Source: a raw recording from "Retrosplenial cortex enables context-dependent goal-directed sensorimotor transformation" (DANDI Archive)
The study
Thirsty head-fixed mice learn to lick for water within 1 s of a brief (3 ms) single-whisker deflection, but only while one of two background noises plays; licking after a tone is always rewarded. The authors ask how context changes the flow of cortical activity from sensation to movement.

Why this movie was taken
It is one of many sessions, not picked for what it shows, and may be uneventful. Awake mouse RD052; left dorsal cortex through the cleared skull, widefield. GCaMP6f in layer 2/3 excitatory neurons (line inferred): brighter means more population calcium, though blood volume also alters brightness. One grey panel of dF/F minus each pixel's 25th percentile in the clip, black -1.2%, white +4.4%. Anterior right, lateral up, midline along the bottom; top right corner is outside the brain. Pixels 27.8 µm (the caption does not say if before or after the 2x enlargement). 200 frames, 0 to 29.85 s, 0.15 s each (15 raw frames averaged), smoothed; single cells and fast sequences are not resolved; no haemodynamic, motion or bleaching correction was added. Pink noise (whisker rewarded). Whisker deflections at 2.9 and 23.0 s, no-stimulus trial at 12.3 s; no lick response in any; other movements not listed. Approximate atlas positions (x from left, y from top, %): whisker S1 (36,42), whisker S2 (34,26), auditory (26,18), tongue/jaw S1 (61,41), tongue/jaw M1 (74,52), anterolateral motor (80,66), whisker M1/M2 (70,81), retrosplenial (43,90).

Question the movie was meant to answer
Does cortical fluorescence change around the whisker deflections or at other times, and if so where and when?

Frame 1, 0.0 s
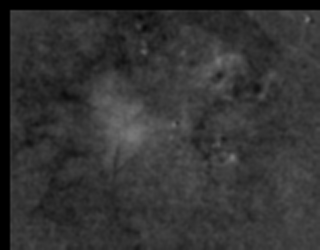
Layer 2/3 excitatory neurons across the left dorsal cortex carry GCaMP6f, so each pixel pools calcium from many cell bodies and their surrounding neurites. Whisker signals normally travel through brainstem and thalamus to the barrel columns of whisker S1. From there, excitation reaches S2 and whisker motor cortex, and in trained mice a rewarded deflection can go on to recruit the tongue and jaw areas that drive licking. This clip asks how far that flow gets when the pink noise says a deflection pays but the mouse does not lick.

No stimulus has yet been delivered in the clip, but the cortex is not uniformly quiet. Whisker S1 sits modestly above its own low baseline, by roughly 1%, as a diffuse patch that is strongest on its anteromedial side and fades laterally toward S2. Spontaneous whisking or ongoing barrel-cortex fluctuation probably explains this, though a change in blood volume could contribute and whisker movements are not reported. Whisker motor cortex, the tongue and jaw areas and retrosplenial cortex stay near baseline. The small paired bright and dark spots in lateral anterior cortex look more like slight brain or vessel displacement than neuronal activity. The deflection at 2.9 s will therefore land on a sensory cortex that is already fluctuating.

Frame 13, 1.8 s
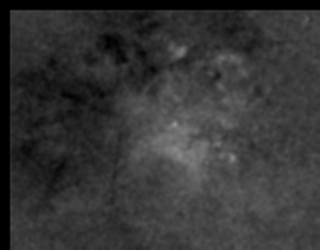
The somatosensory cortex produces a strong spontaneous burst with no task stimulus listed. At 0.3 s calcium rises by roughly 3% in a band running from the anteromedial edge of whisker S1 toward tongue/jaw S1 and spreading medially, probably into limb S1. Weaker signal reaches lateral cortex near S2 and a small medial frontal patch. The S1 patch at 0.0 s was therefore probably the leading edge of this event.

By 0.6 s most of the burst has gone, a collapse that fits GCaMP6f following a short volley of spiking better than a slower blood-volume change. Movement, such as a limb or postural adjustment, is a plausible cause but is not recorded here. Between 0.9 and 1.5 s only small, weak patches appear behind whisker S1. At 1.8 s the medial somatosensory band rises again, to about half the earlier height, while posterolateral cortex stays low, perhaps partly from vascular absorption. Activity thus recurs in the body map about 1 s before the deflection.

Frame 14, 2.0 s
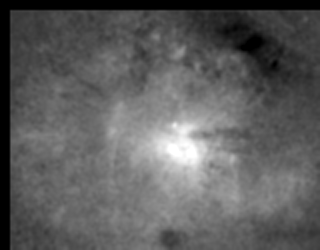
Limb somatosensory cortex fires a second, stronger burst, still about 0.9 s before the deflection, so the whisker stimulus cannot have caused it. Within one 0.15 s step, the weak medial band of 1.8 s grows into a compact focus reaching the display's 4.4% ceiling, medial to tongue/jaw S1 and anteromedial to whisker S1, probably in forelimb S1. Such a fast, local rise fits synchronous layer 2/3 spiking better than a change in blood volume.

Much of the remaining cortex rises by only about 1%, including posterolateral areas that were low and a diffuse frontal patch near whisker M1/M2. Whisker S1 is not the peak. In other awake-mouse recordings, limb movement and arousal produce a similar focal signal with widespread activation, so a paw or postural movement is my best guess. The simultaneous darkening along the anterolateral margin and in thin, vessel-like streaks suggests brain displacement, so some of the weak global rise may be artefact.

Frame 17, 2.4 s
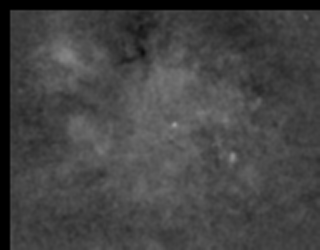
The limb-area burst ends, and its last phase moves backward and medially through somatosensory cortex. At 2.1 s the probable forelimb focus is still near 4% but widens posteriorly; by 2.2 s it has fallen to about 2.5%, and weaker patches remain behind and medial to it, perhaps in hindlimb or trunk S1. A shift in which body regions are engaged during one movement could produce this, though slower decay in those patches is also possible. By 2.4 s limb cortex is within about 1% of baseline, so synchronous spiking has probably stopped; the rapid fall fits GCaMP6f calcium clearance.

As this burst fades, neurons in or just behind auditory cortex become more active, standing out at 2.2 s and weakening by 2.4 s. Sound from a movement or spontaneous activity might explain this; the frames cannot say which. A fainter patch appears behind whisker S1. The widespread rise has also gone, leaving whisker S1 only slightly raised about 0.5 s before the deflection.

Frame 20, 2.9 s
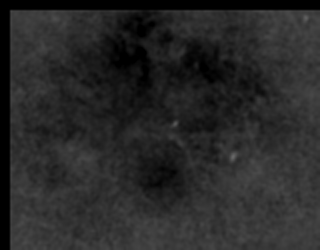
Somatosensory cortex sinks below its resting level just as the whisker is deflected, and whisker S1 shows no evoked rise yet. It has gone from slightly raised at 2.4 s to slightly below baseline at 2.9 s. This 0.15 s average may include little or no time after the 3 ms deflection, so the absence does not show that the signal failed to arrive.

Before the dimming, a small patch in medial S1, probably hindlimb or trunk, stands out at 2.5 s and is gone by 2.7 s. Weak activity also appears farther back, in posterolateral, probably visual, cortex at 2.5-2.7 s, then fades. This may be a spontaneous wave travelling from the auditory-area patch, or separate events.

The deepest dips lie in medial limb cortex and in branching, vessel-like lateral patches. About 0.9 s after the limb burst, increased blood volume absorbing light is my leading explanation, though reduced spiking could contribute. Such dimming could mask a small whisker response.

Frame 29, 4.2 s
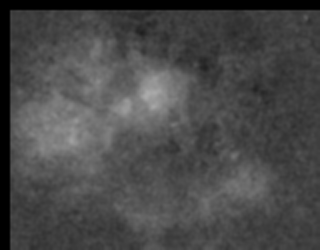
Whisker S1 and S2 now respond to the deflection. At 3.0 s, one 0.15 s step after 2.9 s, separate patches rise by about 1% over whisker S1 and 1.5% over S2, from below baseline, while the rest of the map does not rise; no earlier step in the clip lifts these two areas together so sharply. This timing and pairing fit excitation reaching both whisker areas. Tongue/jaw and anterolateral motor cortex dip slightly instead. In trained mice a whisker stimulus briefly suppresses orofacial cortex, less so on misses [PMC8285666], but the dip here is within ordinary fluctuation. The S1 patch fades by 3.2 s and S2 by 3.3 s.

A larger, later wave starts in posterolateral, probably visual, cortex. It reaches a little over 2% at 3.6 s and includes the auditory region; by 3.8 s a frontal patch near whisker M1/M2 joins it, and by 3.9 s weak activity spans anterior somatomotor cortex as the posterior signal falls. At 4.1 s posterior cortex rebounds to about 2.5% with a weak band over tongue/jaw motor cortex, and at 4.2 s a compact focus appears in anterolateral whisker S1 or adjacent face S1, with frontal activity persisting. Over 1 s after a 3 ms stimulus, whisking, facial movement or arousal is likelier than direct sensory drive; movement is not recorded.

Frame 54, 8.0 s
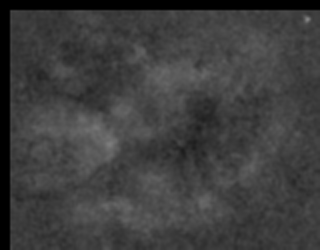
Activity sweeps from posterior and auditory cortex into the face, frontal and body maps, although no task stimulus falls in this interval. At 4.4 s the auditory region reaches about 3.5% while posterior, probably visual, cortex and face S1 near 3%. By 4.5-4.7 s these give way to tongue/jaw S1 and a frontal area around whisker M1/M2 and anterolateral motor cortex, each about 2.5%. Whisker S1 then lights up as a compact 3% focus at 5.0 s, and probable forelimb S1 joins it at 5.1 s, exceeding 3% as the anterolateral margin darkens. Whisking followed by a body movement could drive this order, though neither is recorded.

The burst is below 2% by 5.4 s and gone by 5.6 s. At 6.0 s the medial region lies slightly below baseline, as after the earlier limb burst, from blood-volume absorption, less spiking or both.

Posterior and auditory cortex flare briefly at 5.9 s, and the auditory and S2 regions reach about 2% by 6.5 s. Face S1 and a frontal patch between whisker M1/M2 and anterolateral motor cortex follow at 6.6-6.8 s, much as at 4.2 s. Sensory and motor whisker areas are reciprocally connected, so facial movement could recruit both; the recurrence weakens direct sensory drive as the cause at 4.2 s. Both foci fade by 7.4 s, leaving weak posterior activity through 8.0 s.

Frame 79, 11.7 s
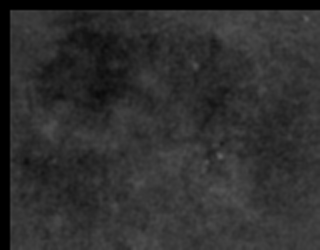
Activity shifts between posterior, probably visual, cortex and the body and face map, with no stimulus listed. The posterior patch of 8.0 s contracts to a 2% focus at the posteromedial edge of whisker S1 by 8.3 s, then fades into weak, diffuse somatosensory activity. Probable forelimb S1 rises briefly at 8.9 s.

The strongest event is a limb burst at 9.5-9.6 s, when forelimb and hindlimb S1 reach about 2% with weaker tongue/jaw S1, while posterior cortex falls below baseline. The anterolateral margin stays bright, so a large body movement is less likely than in earlier limb bursts. It is over by 9.9 s. Posterior cortex then flips quickly: a band appears at 10.4 s, the area dips at 10.7 s and rebounds to about 2% at 10.8 s with diffuse activity across much of the map.

As the posterior signal leaves, whisker S1, tongue/jaw S1 and S2 or auditory cortex stand out at 11.1 s at about 1.5%. They were already raised at 10.8 s and do not jump together as they did at 3.0 s, so spontaneous alternation of cortical networks or slow facial activity fits. By 11.7 s lateral cortex is below baseline, consistent with blood-volume absorption or less spiking; displaced small spots make some of the dimming suspect. The no-stimulus trial has not yet begun.

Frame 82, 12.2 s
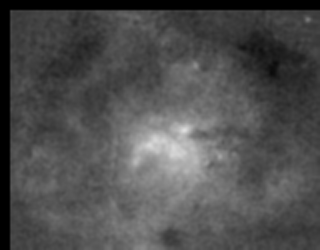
Limb somatosensory cortex launches another strong burst, just before the no-stimulus trial begins at 12.3 s, so the mouse's own activity is the likely source. At 11.8 s most of the cortex is still low, with only a faint arc medial and anterior to whisker S1. By 12.0 s this region rises to about 2%, and by 12.2 s the arc nears 4%, with a compact, brighter focus between limb S1 and tongue/jaw S1. Growth over two 0.15 s steps fits recruitment of layer 2/3 neurons within the body map, probably forelimb and neighbouring areas; whisker S1 lies at its edge.

The rest of the cortex rises more weakly, including a frontal patch. As in the 2.0 s burst, the anterolateral margin darkens and vessel-like edges appear, suggesting brain displacement. This repeated pairing strengthens the case for a paw or postural movement, though movement is not recorded and some of the diffuse rise may be artefact. Raised activity here cannot be read as a trial response.

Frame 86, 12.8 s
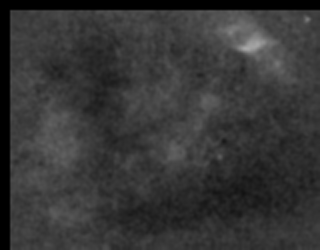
Limb somatosensory cortex peaks and then shuts down as the no-stimulus trial opens, so the trial inherits a burst already under way rather than evoking one. At 12.3 s the gap inside the arc fills and the core nears the 4.4% ceiling, probably as neighbouring body-map columns join in. A small patch lateral to tongue/jaw S1 and a weak medial frontal patch accompany it.

By 12.4 s the core has fallen to roughly 2.5% while weaker signal covers more of whisker S1. A strip toward tongue/jaw S1 outlasts most of the burst at 12.6 s, suggesting slower decay or lingering face-area activity. This rapid loss again fits an end to synchronous firing and GCaMP6f calcium clearance.

By 12.8 s medial limb and frontal cortex are below baseline, from less spiking, early blood-volume absorption or both, while posterior, probably visual, cortex rises weakly. The anterolateral margin switches from dark to bright, supporting brain displacement and hence body movement, though none is recorded.

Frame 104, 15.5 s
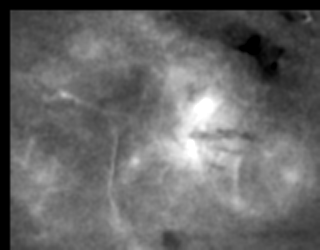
Face and limb somatosensory cortex generate the strongest, widest burst so far, about 3 s after the no-stimulus trial began and with no listed trigger. By 13.2 s a dark band runs from near S2 past whisker S1 into medial limb cortex, consistent with blood-volume absorption after the earlier burst, though less spiking could add to it. Lateral face S1 breaks through this dip at 13.4 s as a compact patch of about 2.5% that is gone one step later. Probable forelimb S1 follows at 13.7 s, also about 2.5%, just after sharp vessel edges and a darker anterolateral margin at 13.5 s suggest movement; it has stopped by 14.1 s, leaving whisker S1 below baseline through 14.6 s.

The same face S1 area rises again at 15.0 s and nears 3% at 15.2 s. By 15.5 s tongue/jaw S1 and probable forelimb S1 both reach the ceiling, with weaker auditory, hindlimb or trunk, and frontal foci, while whisker S1 stays comparatively low. Face activity thus twice precedes limb activity by a fraction of a second, and combined face and paw movement, perhaps grooming, could recruit this pattern. The dark anterolateral margin and sharp vessel edges suggest the largest brain displacement yet, so the diffuse rise is partly suspect.

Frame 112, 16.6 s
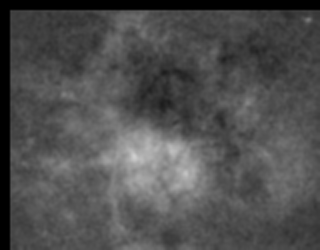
Limb somatosensory cortex sustains the burst for about another second as the face area drops out, so activity moves medially and backward through the body map. By 15.6 s probable forelimb S1 has expanded at the ceiling; by 15.9 s tongue/jaw S1 has lost its strong focus, while a compact posteromedial spot, probably hindlimb S1, lights up. A broad patch fills the limb map at 16.1 s, partly fades at 16.2 s, then strengthens again with several foci at 16.5 s before falling to roughly 2% at 16.6 s.

This renewal suggests repeated volleys of layer 2/3 spiking rather than slow GCaMP6f decay alone. Movement passing from face to paws and trunk, as in grooming or a struggle, could produce it, though none is recorded. The limb signal stays strong as the anterolateral margin recovers, so brain displacement is unlikely to explain it. Cortex between whisker and tongue/jaw S1 meanwhile sinks below baseline, through blood-volume absorption, less spiking or both.

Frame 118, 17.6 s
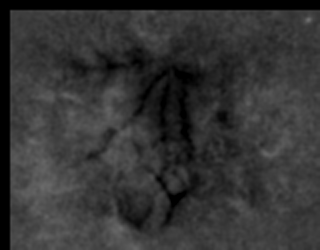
Limb somatosensory cortex ends its long burst, and its blood supply becomes the dominant signal. Between 16.8 and 17.1 s, local groups of layer 2/3 neurons still fire in turn: a posterior limb focus is joined by a more medial one, probably hindlimb or trunk S1, while another patch brightens behind whisker S1, near posterior parietal or visual cortex. These foci weaken at 17.2 s, and by 17.4-17.6 s the limb map is close to baseline, fitting the end of repeated volleys and GCaMP6f calcium clearance.

Meanwhile, a branching vascular pattern darkens first over the face-whisker region and then medially, sharpest at 17.6 s, when a forked vessel also stands out in limb cortex. The face-then-limb order follows the earlier activity. This fits functional hyperaemia, in which active tissue dilates its vessels and extra haemoglobin absorbs light, and strengthens the blood-volume explanation for earlier dips. Brain displacement may sharpen some edges, and tissue between vessels may also be spiking less.

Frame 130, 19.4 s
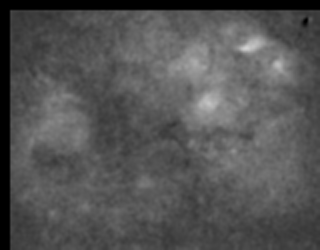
Limb somatosensory cortex drops into the clip's deepest dip, then activity resumes outside it. By 17.9 s, the vessel-shaped darkening has filled the tissue between vessels across limb S1 and into face S1, where the burst was strongest. It is widest at 18.0 s, when posterior cortex darkens too, and its core stays below the display range until about 18.5 s, so its depth is unknown. Blood volume spreading from dilated arterioles into the capillary bed would fit, unmasked as residual calcium cleared, and blood absorption alone could make such a dip. The core is back near baseline by 18.8 s; returning calcium could hide part of a longer blood response, and a pause in spiking may have deepened the dip.

Posterior, probably visual, cortex rises from 18.1 s. At 18.8 s a patch just anterior to whisker S1, probably face S1, joins it with weaker signal near S2, and reaches about 2% at 18.9 s as posterior cortex falls. By 19.1 s activity centres on tongue/jaw S1, which nears 3% by 19.4 s as a more lateral face patch persists and posterior cortex recovers. Facial movement is a plausible cause, though unrecorded. The bright anterolateral margin spots coincide with renewed brain displacement, so they are poor evidence for motor-cortex firing.

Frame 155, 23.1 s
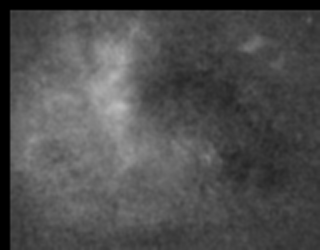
Whisker S1 and S2 light up together at the second deflection at 23.0 s, on top of a posterior wave that had already begun. Posterior, probably visual, cortex pulses to about 2% at 22.4 s, leaving an arc that touches the edge of whisker S1 at 22.5 s, and pulses again at 22.8 s, before the stimulus. In the 0.15 s step that includes the deflection, whisker S1 and S2 each gain nearly 1% as this signal spreads forward. At 23.1 s they jump by another 1% or so to separate peaks near 2.5%, while posterior cortex falls and tongue/jaw and anterolateral motor cortex do not rise. That focal jump, like the one at 3.0 s, is probably stimulus-evoked; the preceding step is ambiguous.

Beforehand, the face map was active: tongue/jaw S1 and a patch toward whisker S1 were both bright at 20.0 s, with a frontal patch at 20.4 s, but only the patch toward whisker S1 remained strong at 20.6 s. Activity then spread into posterior and body cortex and peaked at 21.5 s, when limb S1 exceeded 3% and whisker S1 2% as the anterolateral margin dimmed, so a body movement is likely. By 22.2 s this had subsided and parts of face and medial cortex lay below baseline, consistent with blood-volume absorption, reduced spiking or both.

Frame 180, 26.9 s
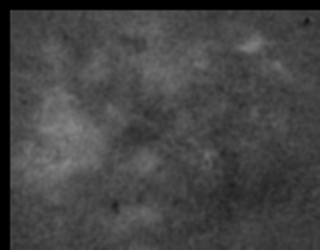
The whisker response is joined within about a quarter of a second by limb cortex, so body movement probably overtakes the sensory signal. At 23.3 s whisker S1 and S2 are near 3%, and probable forelimb S1 leaps from about 1% to 3%. The anterolateral margin darkens and edges sharpen in the same step, suggesting brain displacement, so the weaker rise over whisker M1/M2 and the rest of the map is partly suspect. Tongue/jaw motor cortex gains no more than the map as a whole, with no sign of a licking sequence. Whisker S1 falls below 2% by 23.4 s and to about baseline by 23.9 s, while the limb focus outlasts it. At 24.3 s face-whisker cortex dips again, from blood-volume absorption, reduced spiking or both.

At 24.9 s retrosplenial cortex gives its clearest activity so far, for one step, together with posterior, probably visual, cortex. These areas are densely interconnected, so a shared internally driven event is plausible, though a midline vessel may shape the strip's sharp edge.

By 25.6 s a compact spot in whisker S1 rises with lateral face S1 and weaker tongue/jaw-anterolateral motor cortex. Self-generated whisking or facial movement is likelier than a response 2.6 s late. Weak anterior signal persists at 26.3 s, then posterior cortex recovers modestly by 26.9 s.

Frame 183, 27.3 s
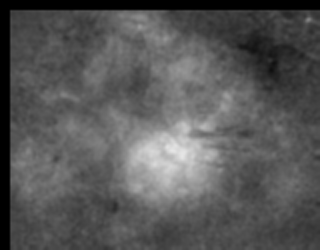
Limb somatosensory cortex fires another strong burst, about 4.3 s after the second deflection, too late to be direct whisker drive. At 27.0 s the posterior signal is fading, a small spot stands out at the posterior edge of whisker S1, and medial anterior cortex is below baseline. Probable limb S1 then rises to about 2% at 27.2 s and nearly 4% at 27.3 s, filling a broad patch that likely spans forelimb and hindlimb maps, with a weaker extension into tongue/jaw S1. Whisker S1 stays comparatively low.

The anterolateral margin is already dark and vessel edges are sharp at 27.2 s, while the limb signal is still building. Body movement may therefore be under way as sensory feedback from the limbs recruits layer 2/3, although GCaMP6f's slower rise could also produce this lag. Vessel edges change orientation by 27.3 s, suggesting that the brain is still shifting, so the weak widespread rise is suspect; the compact limb burst is not easily explained that way.

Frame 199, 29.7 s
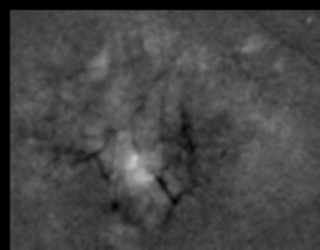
Limb somatosensory cortex turns the burst into repeated volleys, with sensorimotor cortex joining and the activity then withdrawing backward and medially. Probable forelimb S1 holds the ceiling at 27.5-27.6 s, and at 27.8 s tongue/jaw S1 and a broad frontal area, around anterolateral motor cortex and M1, rise to about 2-3%. A whole-body movement could drive this, but the very dark anterolateral margin indicates brain displacement, which could itself produce much of the broad frontal rise.

At 28.2-28.4 s a more medial, probably hindlimb, area reaches the ceiling as the forelimb signal falls, and the margin has by then recovered, so displacement does not explain this volley. The hindlimb area saturates again at 28.7 s, a patch behind whisker S1 joins it at 28.8-28.9 s, and at 29.3 s hindlimb or trunk S1 saturates across its largest core, with weaker posterior signal. These renewed rises mean new spiking rather than slow calcium decay.

Vessels begin to darken over face cortex by 28.4-28.7 s, about 1 s after the forelimb and face peak, and are darkest over face and forelimb cortex at 29.7 s, about 2 s after it, again fitting functional hyperaemia. By then only a small focus near 3% remains in the hindlimb area. The clip's largest signals thus follow probable movement more than whisker deflection.

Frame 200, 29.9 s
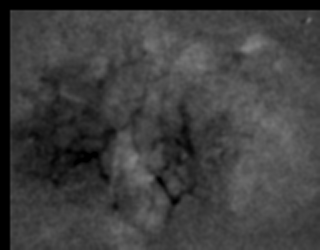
Hindlimb or trunk S1 ends its volleys as the clip closes. The remaining focus falls from about 3% to under 2% within one 0.15 s step, fitting an end to synchronous layer 2/3 spiking and GCaMP6f calcium clearance.

Posterior, probably visual, cortex behind whisker S1 drops below baseline in the same step, deepest along a branching vessel that was already dark at 29.7 s. The vascular pattern fits blood-volume absorption, but tissue between the branches also darkens, too quickly for vessel dilation alone. Probably the weak posterior activity seen at 29.3 s is ending and its clearing calcium unmasks the extra haemoglobin, though brain displacement could contribute. Vessels over face and forelimb cortex stay dark, so hyperaemia from the earlier burst persists there.

Lateral face cortex gains only a faint patch. Recovery from this dip lies beyond the clip, and the raw signal cannot separate neuronal silence from blood.

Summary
Layer 2/3 excitatory neurons report their pooled spiking through GCaMP6f calcium. Whisker input normally reaches S1 and then S2 and motor cortex, while body movement and internal state also drive the cortical map. Here these other sources dominate most of the clip.

Limb somatosensory cortex burst at 2.0, 5.1, 12.2-12.3, 15.5-16.6, 21.5, 23.3 and 27.3-29.7 s, each time with changes at the brain margin that suggest movement; weaker limb events fell at 0.3, 9.5 and 13.7 s. The two long bursts shifted from the face or forelimb map toward hindlimb or trunk S1. Vessel-shaped darkening followed them, most widely at 18.0 s, probably mainly from blood volume. Whisker S1 and S2 jumped together at 3.0 s and 23.1 s, just after the two deflections. Between bursts, activity alternated among posterior, auditory, face-whisker and frontal areas, as at 4.4-4.7, 6.3-6.8 and 24.9-25.6 s. At the close, hindlimb or trunk activity was ending while posterior cortex fell below baseline.

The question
Yes, though most fluorescence change lies away from the deflections. Whisker S1 and S2 rose by about 1-1.5% at 3.0 s, and by about 2% to near 2.5% across the two steps ending at 23.1 s. Relative to the rest of the map, these were the two sharpest joint one-step rises of S1 and S2 in the clip, so an evoked response on both trials is likely. Two trials are still few, and a posterior wave already present at 22.8 s probably added to the second. Limb S1 and signs of displacement followed at 23.3 s, so movement soon overlaps that response. Tongue/jaw motor cortex showed no rise of its own, in line with the absence of licking; in two whisker trials of this mouse that ended in licks, motor areas rose by about 1.5-3% within 0.3-0.45 s. The limb burst at 12.2-12.3 s began before the no-stimulus trial. Blood volume and brain displacement limit negative findings, and one context with no licks cannot test context dependence.

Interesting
1. Limb activity travelled from the face or forelimb map toward hindlimb or trunk S1 at 15.5-17.1 and 27.5-29.7 s. This could be sensory feedback from a stereotyped movement such as grooming or a struggle. I am confident of the shift, but unsure of its cause; paw and face video aligned to many bursts would test it.

2. Vessels began to darken about 1 s after local activity and were darkest about 2 s after it. A GFP control mouse in the same dataset, which carries no calcium signal, shows a similar limb-centred vascular dip, so blood alone can make it. That dip lasted about 2.5 s, against about 1.2 s here; returning calcium, a spiking pause or a difference between mice could explain this (low confidence). Interleaved 405 nm or green reflectance imaging, with electrophysiology, would separate them.

3. The whisker-area signal looked weaker at 3.0 s than at 23.1 s mainly because it started from a dip; the one-step jumps, relative to the map, were similar. The larger total at 23.1 s came with a posterior wave. Prior cortical state might therefore add to the sensory response rather than scale it (low confidence, two trials). Sorting many haemodynamically corrected trials by pre-stimulus activity and movement would tell.

